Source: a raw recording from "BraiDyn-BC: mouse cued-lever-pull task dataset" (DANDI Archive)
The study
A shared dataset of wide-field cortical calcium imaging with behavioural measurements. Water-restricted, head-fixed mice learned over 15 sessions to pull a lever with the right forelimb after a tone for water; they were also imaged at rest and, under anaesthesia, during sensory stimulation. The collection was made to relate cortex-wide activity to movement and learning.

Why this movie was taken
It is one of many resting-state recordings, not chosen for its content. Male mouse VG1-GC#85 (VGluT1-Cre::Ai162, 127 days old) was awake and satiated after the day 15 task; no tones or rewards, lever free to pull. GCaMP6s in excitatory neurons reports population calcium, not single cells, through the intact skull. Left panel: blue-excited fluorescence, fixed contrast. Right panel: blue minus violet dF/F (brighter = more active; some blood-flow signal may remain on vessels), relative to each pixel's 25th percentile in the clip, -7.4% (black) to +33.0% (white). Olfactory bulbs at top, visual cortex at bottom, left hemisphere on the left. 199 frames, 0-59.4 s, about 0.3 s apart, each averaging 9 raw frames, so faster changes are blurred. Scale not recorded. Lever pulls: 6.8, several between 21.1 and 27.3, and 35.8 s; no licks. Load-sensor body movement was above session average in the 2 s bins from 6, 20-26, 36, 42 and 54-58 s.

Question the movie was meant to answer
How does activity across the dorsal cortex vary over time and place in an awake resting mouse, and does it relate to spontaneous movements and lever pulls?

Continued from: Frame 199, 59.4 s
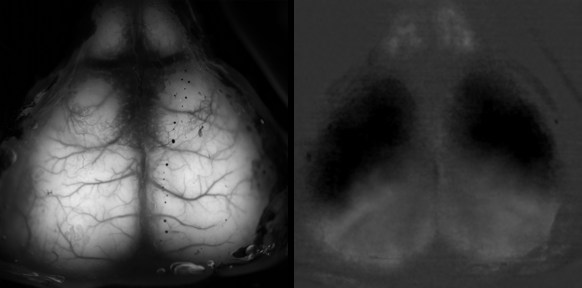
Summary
Excitatory neurons across dorsal cortex act as coupled, mostly bilateral networks, probably through callosal, corticocortical and shared thalamic or arousal inputs; GCaMP6s sums and prolongs their firing. Starting quiet at 0.0 s, the cortex cycled between two main states. In one, anterolateral frontal and lateral, probably orofacial or whisker-related, areas were active (18.6, 31.8, 48.0 s), or frontal cortex alone (11.4 s). In the other, parietal and posterior areas, probably including limb and trunk somatosensory cortex, were active while frontal and lateral cortex often fell below baseline (21.9, 25.2, 38.1, 55.2 s). Nearly cortex-wide rises led into the parietal state at 6.6, 20.4, 35.7 and 42.0 s, but into the frontal-lateral state after 30.6 s. Frontal cortex led recovery from troughs at 44.1-45.3 s and joined lateral cortex in doing so at 49.5-50.4 s. The longest unbroken parietal-posterior episode, about 53.7-58.5 s, needed renewed firing. By 59.4 s it had ended above deep frontal-lateral troughs.

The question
The movie answers this partly. Activity varies within fractions of a second to several seconds, in recurring, largely mirror-image patterns rather than uniformly. Parietal-posterior activity follows body movement closely: parietal cortex averaged about 15% in 2 s bins with above-average movement and 3% in the others (rank correlation about 0.75), and a similar parietal link appeared in recordings from three other resting mice. Anterolateral frontal activity tended to be lower during movement here, but not consistently in those mice. The link is not exclusive: parietal cortex also rose without detected movement, to about 15% at 30.6 s and 8-9% at 45.3 and 50.4 s, and large frontal activity occurred at 11.4 s. Pulls are neither required nor enough, since 42.0-42.6 and 53.7-58.5 s show the pattern without one, the 20.4 s rise precedes its pull, and parietal activity drained while the lever was pulled at 22.1-23.5 s. One minute and 2 s movement bins cannot separate movement, feedback and arousal. Brief midline vessel signals (6.6, 53.4-53.7 s) and scattered light may add to the broadest rises.

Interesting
1. The olfactory bulbs usually brighten with movement and the parietal state (21.3, 25.2 s) but can part from it: they fall to baseline at 56.4-57.6 s while parietal cortex stays near 20%, and stay low during the broad rise at 47.4 s. Mitral and tufted cells lock to sniffing in awake mice (PMC7378796), so breathing may explain this. The dissociation is fairly certain, its cause not; record respiration, and block the nostrils.

2. A left posterolateral band peaks with pulls (21.0-22.2 s) and without one (57.0-58.2 s). It may mark posterior whisker or association cortex receiving right-sided input. Recurrence is clear, identity uncertain; map it with single-whisker, limb and sound stimulation, and film both sides of the body.

3. Frontal and lateral cortex sink deeply during or after parietal episodes (23.1, 38.1-39.0, 43.8, 59.4 s). Inhibition or lost thalamic drive could silence them, as electrodes showed for orofacial cortex in a licking task (PMC8285666), but delayed blood volume could contribute, and the percentile baseline makes "below" relative. The sequence is likely real, suppression only possible; test with electrode recordings, interneuron imaging and a calcium-insensitive fluorophore under the same correction.

